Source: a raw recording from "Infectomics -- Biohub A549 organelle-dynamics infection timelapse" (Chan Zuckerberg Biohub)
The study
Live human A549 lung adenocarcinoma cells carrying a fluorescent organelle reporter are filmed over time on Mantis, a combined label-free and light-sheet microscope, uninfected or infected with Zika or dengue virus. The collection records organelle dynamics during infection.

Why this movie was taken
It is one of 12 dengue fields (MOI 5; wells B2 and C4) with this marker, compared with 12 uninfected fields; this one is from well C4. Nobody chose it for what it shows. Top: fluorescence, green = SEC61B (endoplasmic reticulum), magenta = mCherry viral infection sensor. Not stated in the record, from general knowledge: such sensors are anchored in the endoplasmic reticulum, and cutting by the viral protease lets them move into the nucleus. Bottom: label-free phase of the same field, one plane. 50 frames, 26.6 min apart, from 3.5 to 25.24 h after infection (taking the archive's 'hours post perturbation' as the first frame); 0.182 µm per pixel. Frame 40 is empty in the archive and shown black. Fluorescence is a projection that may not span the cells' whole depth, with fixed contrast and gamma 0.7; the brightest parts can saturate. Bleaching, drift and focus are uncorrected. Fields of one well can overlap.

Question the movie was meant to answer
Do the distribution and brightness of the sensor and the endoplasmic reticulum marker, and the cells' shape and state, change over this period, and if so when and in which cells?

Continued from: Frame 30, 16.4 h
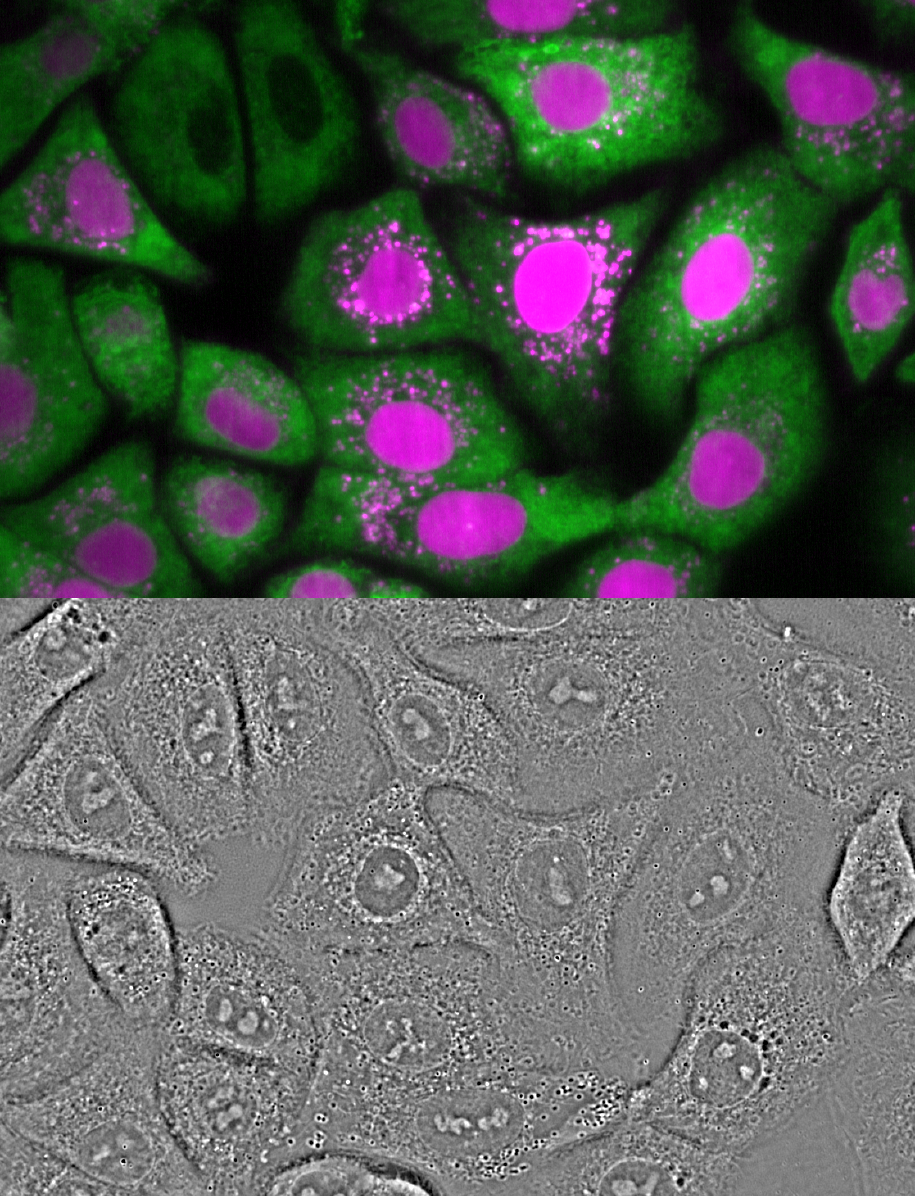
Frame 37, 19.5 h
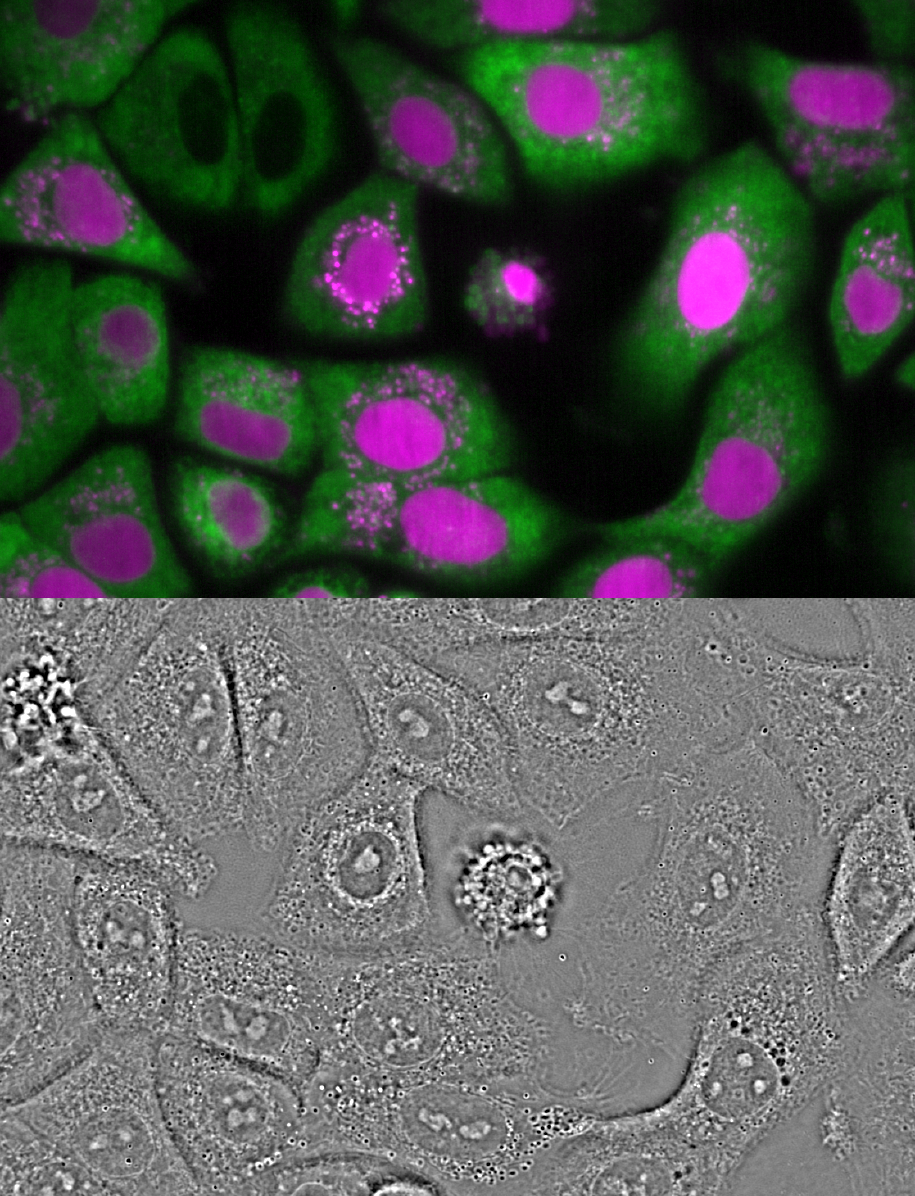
Two cells die in this interval, the first clear deaths here, and both go abruptly. The vacuolated cell at the upper left, with only modest nuclear sensor, is still spread with a nucleolus at 17.2 h and a blebbed mass by 17.7 h. The central cell's nucleus and ER look normal until 18.6 h. By 19.0 h its upper edge has pulled in and its sensor-filled nucleus is smaller and uneven, though its nucleolus still shows, and by 19.5 h it is a small, blebbed ball with a condensed, sensor-bright nucleus and little SEC61B signal. Shrinkage, blebbing and nuclear condensation fit apoptosis, though no caspase marker confirms it. The ER signal may be lost through breakdown or leakage, or because the detached body sits out of focus.

The central cell was the first to fill its nucleus with sensor, which could mean advanced infection. But the bright right-hand neighbour's nucleus is saturated too and that cell looks healthy, while the upper-left cell died with modest signal, so sensor level alone does not predict death.

The other cells keep intact ER and nucleoli, and a small cell at the left flattens as its nuclear sensor becomes distinct. The sensor-poor pair stays dark. Neighbours have not yet filled the vacated space.

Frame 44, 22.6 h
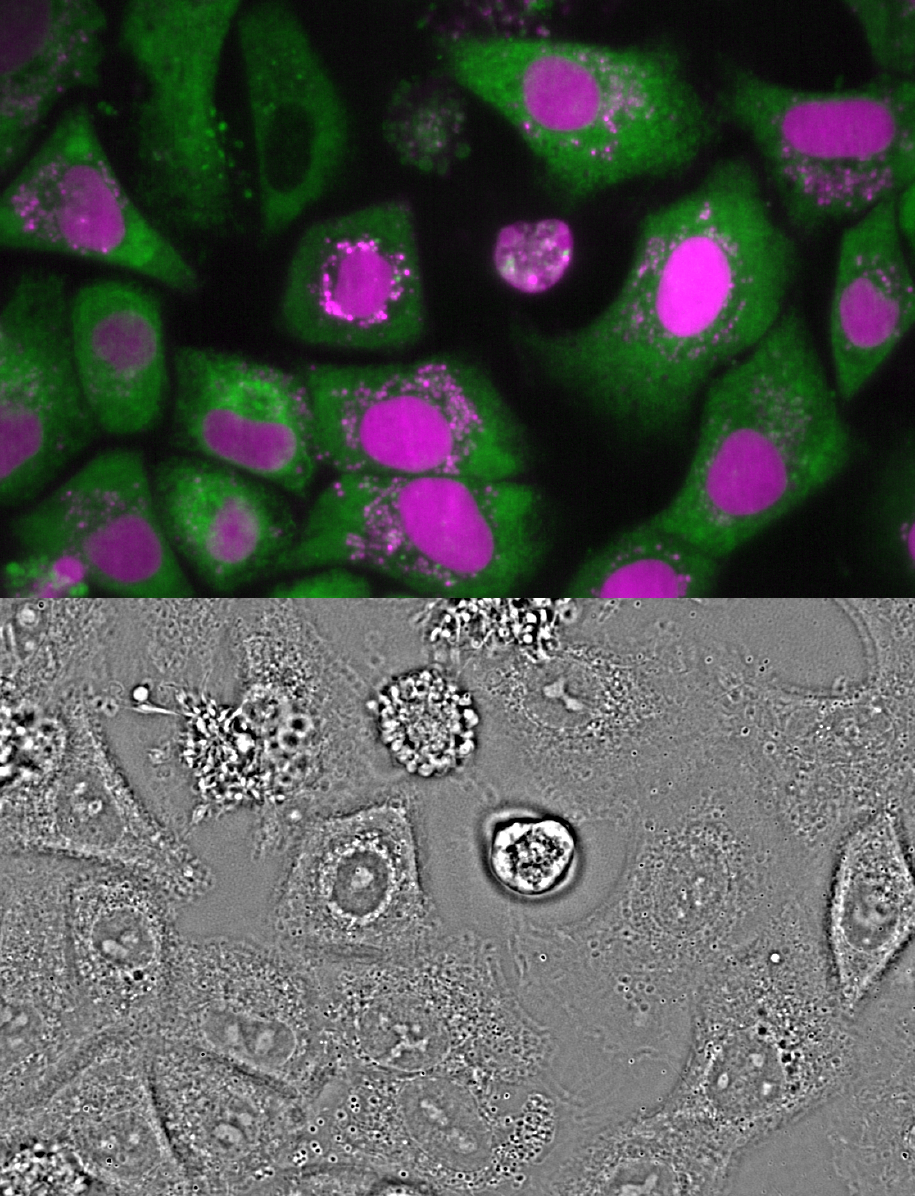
Cell death now spreads through the field, with at least four new collapses. The left cell of the sensor-poor pair rounds and blebs by 19.9 h, its SEC61B breaking into scattered pieces. A cell at the top edge follows by 21.2 h, the small sensor-positive cell between the pair and the SEC61B-bright upper cell by 22.1 h, and one in the lower left corner by 22.6 h. The small upper cell looks normal at 21.7 h, so execution takes under an hour. Uninfected cells of the same experiment show no such blebbing deaths over these hours, which favours infection over imaging stress as the cause. Death of a sensor-poor cell shows that nuclear mCherry is not required; it may be infected but reporter-poor, or a bystander.

The central cell's condensed nucleus is lost as a single body by 19.9 h; the remains bleb, then tighten into a smooth ball by 22.1 h. It still holds both markers, arguing against complete lysis. The upper-right cell that rounded and recovered early on is still spread and alive.

Survivors keep sensor-filled nuclei. The bright right-hand neighbour spreads into the vacated space, and a sensor-poor cell spreads alongside the dead pair member. Both daughters of the earlier division gather SEC61B beside their nuclei, the upper one indenting, possibly ER remodelling.

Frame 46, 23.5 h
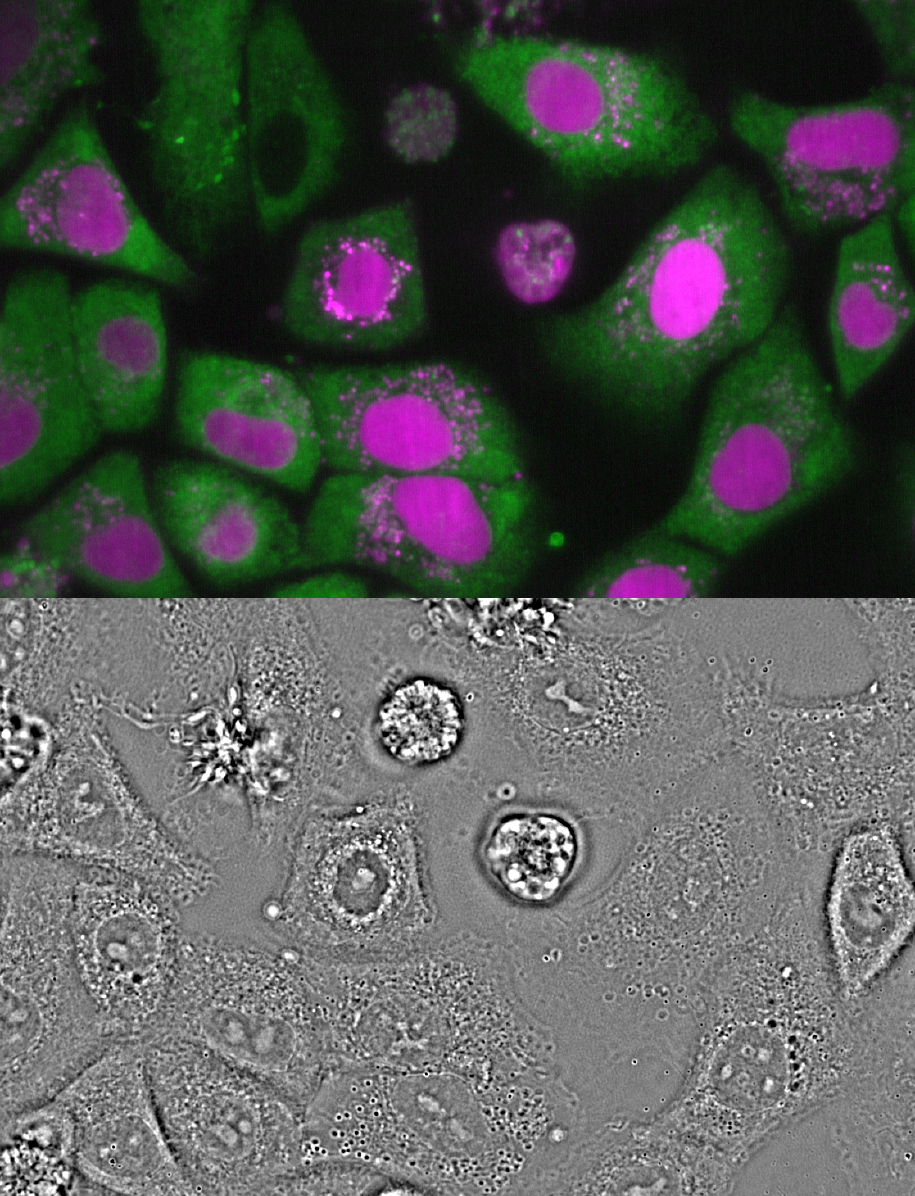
Death pauses over this interval: no further cell collapses, and the already dead cells condense and break down. The small upper cell's loose rosette of blebs tightens into a compact ball by 23.0 h. The dead pair member shrinks to a spiky remnant still tethered by thin strands, probably retraction fibres. The central cell's remains become lobed and their SEC61B patches fade, which leakage or proteolysis would explain. The lower left corpse's bright sensor body is no longer in view; such detached bodies can simply leave the imaged plane.

The survivors show little further change in nuclear sensor and keep their nucleoli and cytoplasm-filling ER, so a filled nucleus can persist for hours without death. The bright right-hand neighbour keeps its extension into the vacated space, its tip shifting only slightly, so it has partly occupied the gap without closing it.

The SEC61B clusters beside the two daughters' nuclei largely disperse by 23.5 h, weakening my suggestion of ER remodelling; transient crowding beside the nucleus is likelier than a lasting replication compartment.

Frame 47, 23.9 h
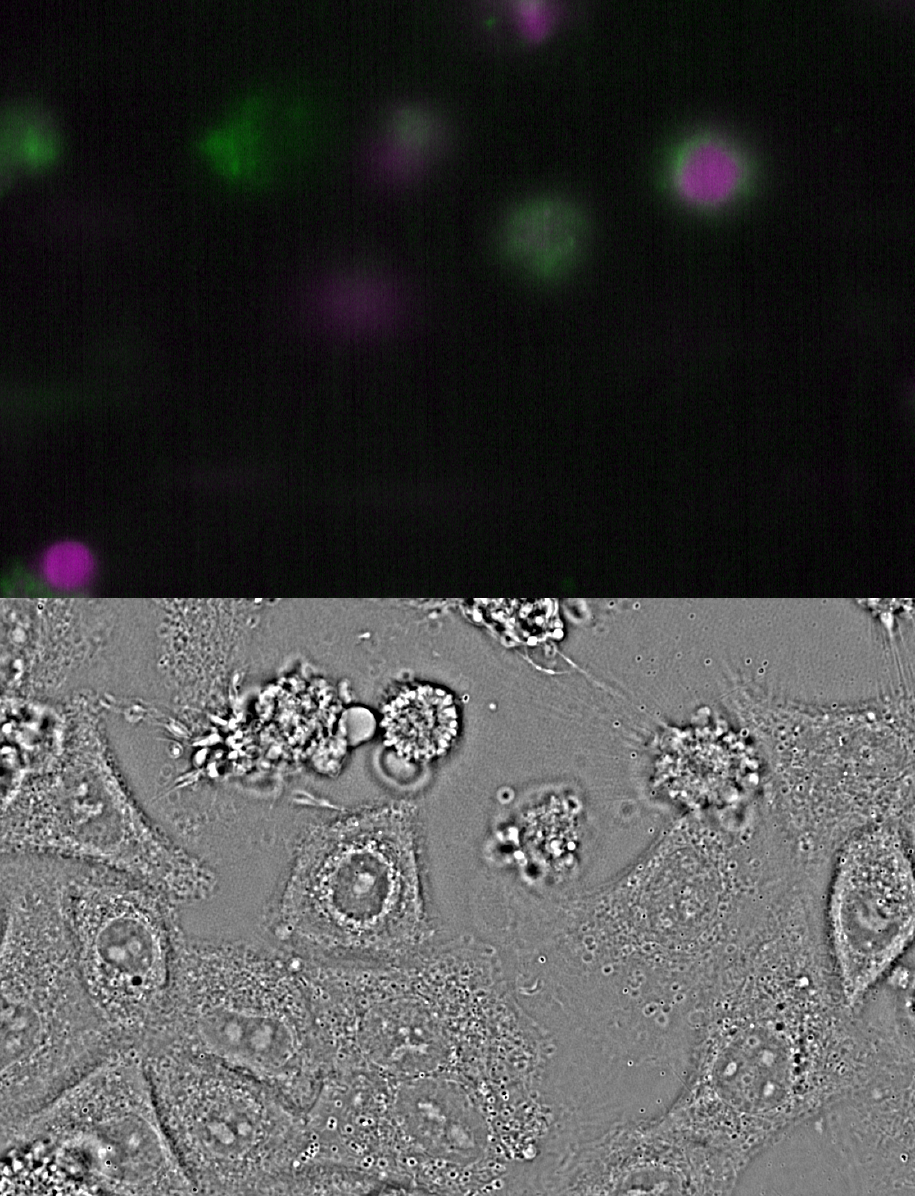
Death resumes: two cells collapse within this one frame interval, and a third probably does. The SEC61B-bright upper cell, spread with a sensor-filled nucleus at 23.5 h, pulls toward its right-hand end, trailing retraction fibres, and becomes a blebbed ball with a sensor-filled core inside an SEC61B shell. The surviving member of the sensor-poor pair also contracts into a blebbed mass beside its dead partner, with SEC61B but little sensor. A new blebbed body with fibres appears at the upper right corner, where a spread cell lay before. Execution is again fast whatever the sensor load.

The near-total loss of fluorescence elsewhere is not ER collapse: the fluorescence plane has apparently shifted above the flat cells, whose outlines and nucleoli remain intact in phase. Nuclear sensor therefore cannot be judged. The lower left corpse's bright sensor body is visible again, which fits a body lying above the attached cells.

Smooth blisters swell from the dead small upper cell, probably secondary necrosis, and the central corpse fragments.

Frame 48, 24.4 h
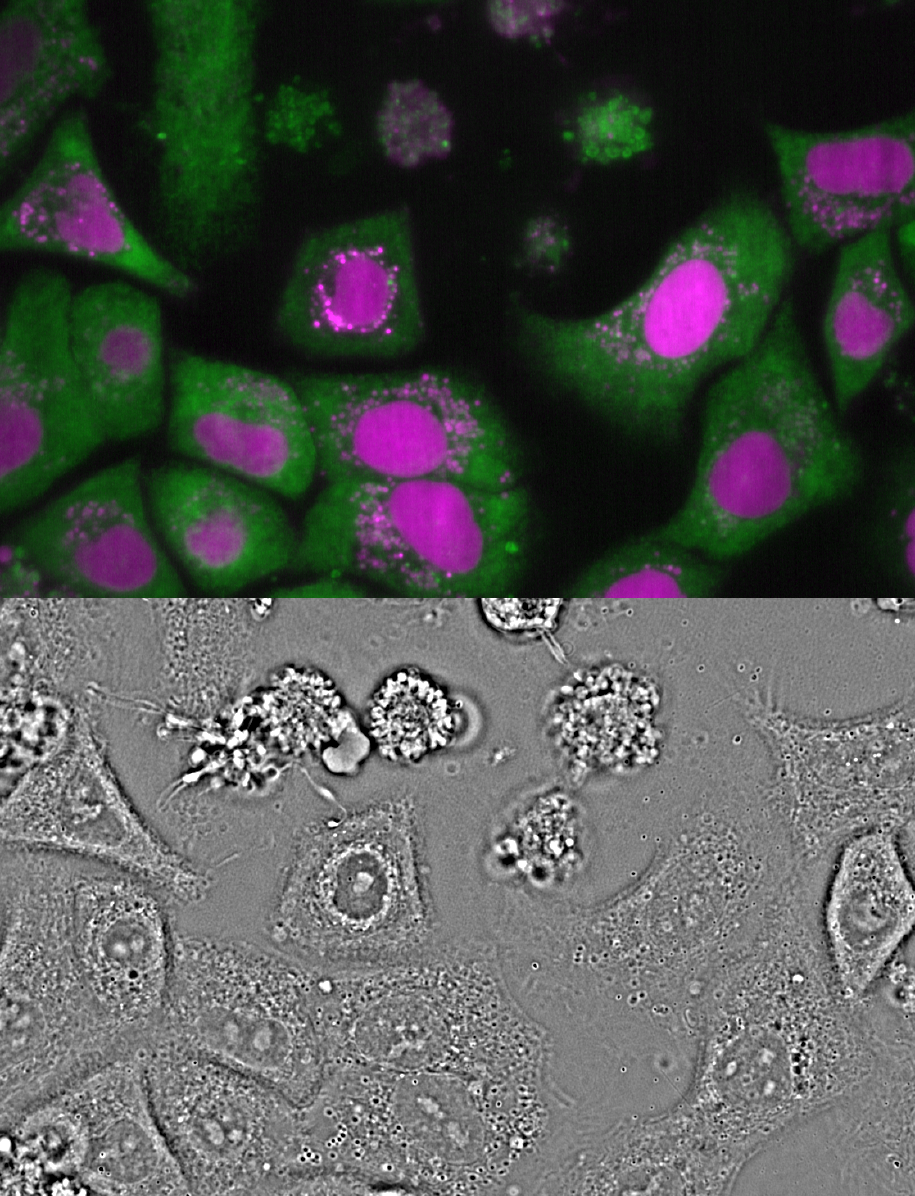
The survivors come through with nuclei and ER intact and no new cell collapses: with the flat cells back in the fluorescence plane, SEC61B again fills their cytoplasm, and most nuclei hold abundant sensor. This confirms that the 23.9 h blackout was focal. The bright right-hand neighbour still has the brightest nucleus of the survivors, now just below display saturation, and stays spread, so a heavy load of apparently freed mCherry is still not lethal in itself. The spread sensor-poor cell also survives.

The newly dead SEC61B-bright cell has lost its attachments: its retraction fibres are gone and it has shifted toward the central corpse. Its blebs are outlined by SEC61B, so ER membrane is probably packed into them. Its sensor core is missing from view, but probably lies above this plane, as the lower left corpse's bright body may too. The more recently dead pair member tightens into a rounder ball, while the blister beside it buckles. The small upper corpse's blister is gone from its lower side and a faint one now bulges from its right, so these blisters may deflate, or the corpse may have turned.

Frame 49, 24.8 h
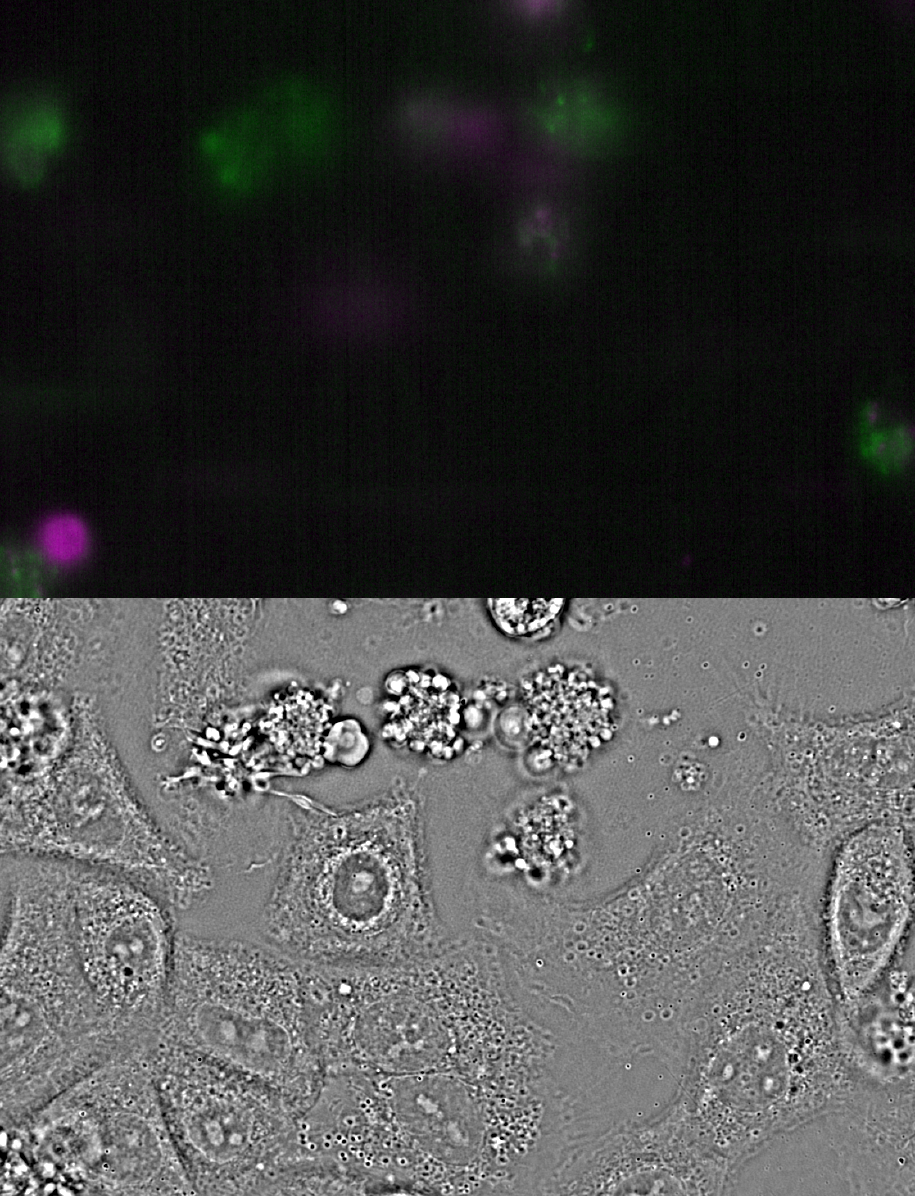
The attached survivors still hold together while the corpses continue to break down, and no attached cell clearly collapses. Phase shows their outlines and nucleoli intact; the fluorescence plane has again moved above them, so the darkness is not ER or sensor loss. Faint sensor haze over the cell with the ring of perinuclear puncta suggests its nucleus stands taller than its neighbours'.

The floating corpse of the SEC61B-bright cell drifts toward the dead small upper cell, and smooth blisters now lie between them. Blurred sensor without clear SEC61B overlies this region, so mCherry may fill the blisters while ER is excluded, as in secondary necrosis, though a sensor core above the plane could look similar. The dead pair's blister is rounded again, so its membrane had probably buckled without bursting. The lower left corpse's sensor body reappears, confirming that it lies high.

An SEC61B-bearing blebbed body comes further into view at the right edge; it could be a new death or a drifting corpse.

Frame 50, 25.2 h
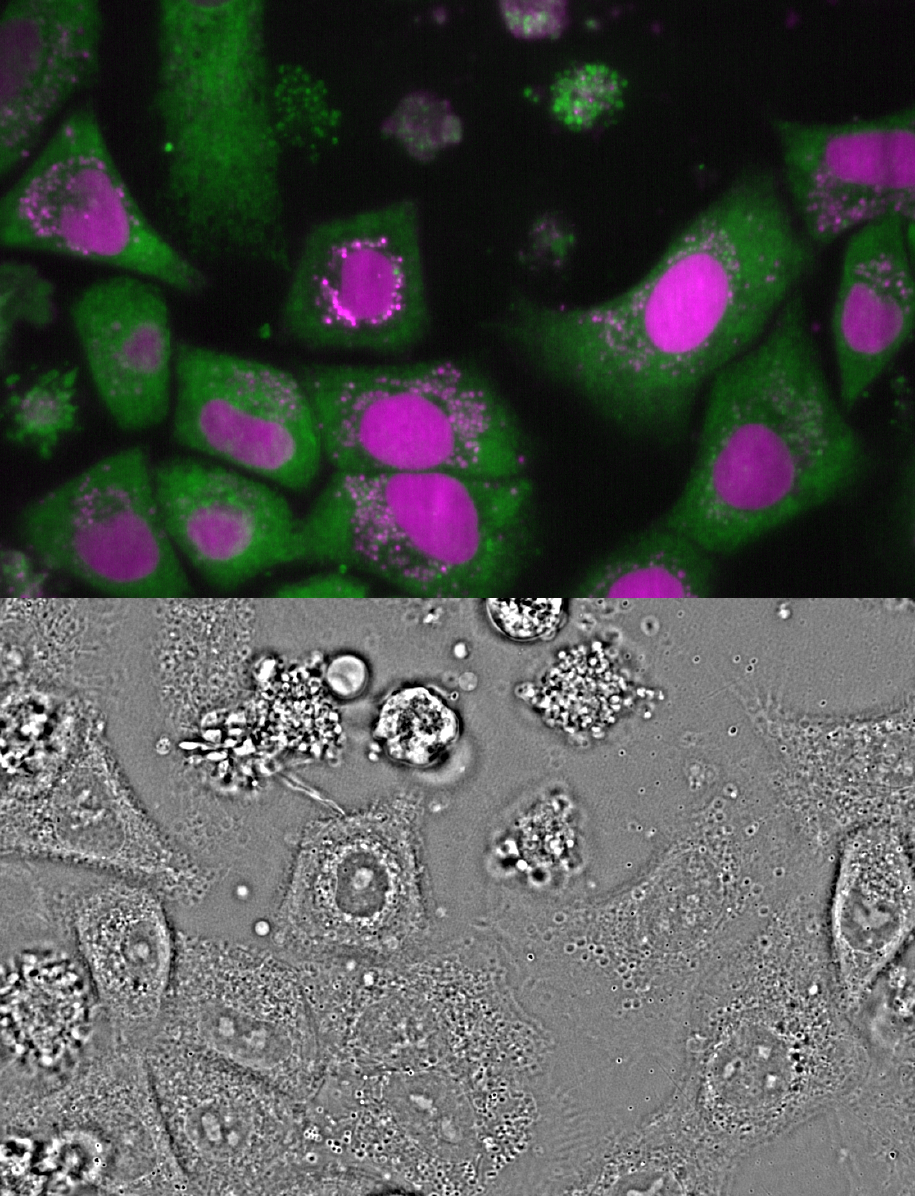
One more cell dies as the record ends: the left-edge cell, still spread with a visible nucleus and nucleoli at 24.8 h, is now a blebbed ball with ragged SEC61B fragments and little sensor. Its narrow neighbour pulls inward and narrows but keeps its nucleus and ER, so losing the adjoining cell may have freed it to retract.

With the fluorescence plane back on the attached cells, most survivors show sensor-filled nuclei, cytoplasmic ER and nucleoli, so the last darkness was again focal. The bright right-hand neighbour remains the brightest, though below saturation, and alive, and the spread sensor-poor cell survives too.

The small upper corpse rounds into a smoother ball and the blisters between it and its floating neighbour are gone, leaving their mCherry content unresolved.

Overall, nuclear sensor rises early and deaths follow many hours later, without preceding ER collapse. Uninfected cells of the same experiment show neither nuclear sensor accumulation nor blebbing deaths over this period. Both changes therefore go with infection, and the first fits dengue protease activity, though the link in any one cell is inferred.

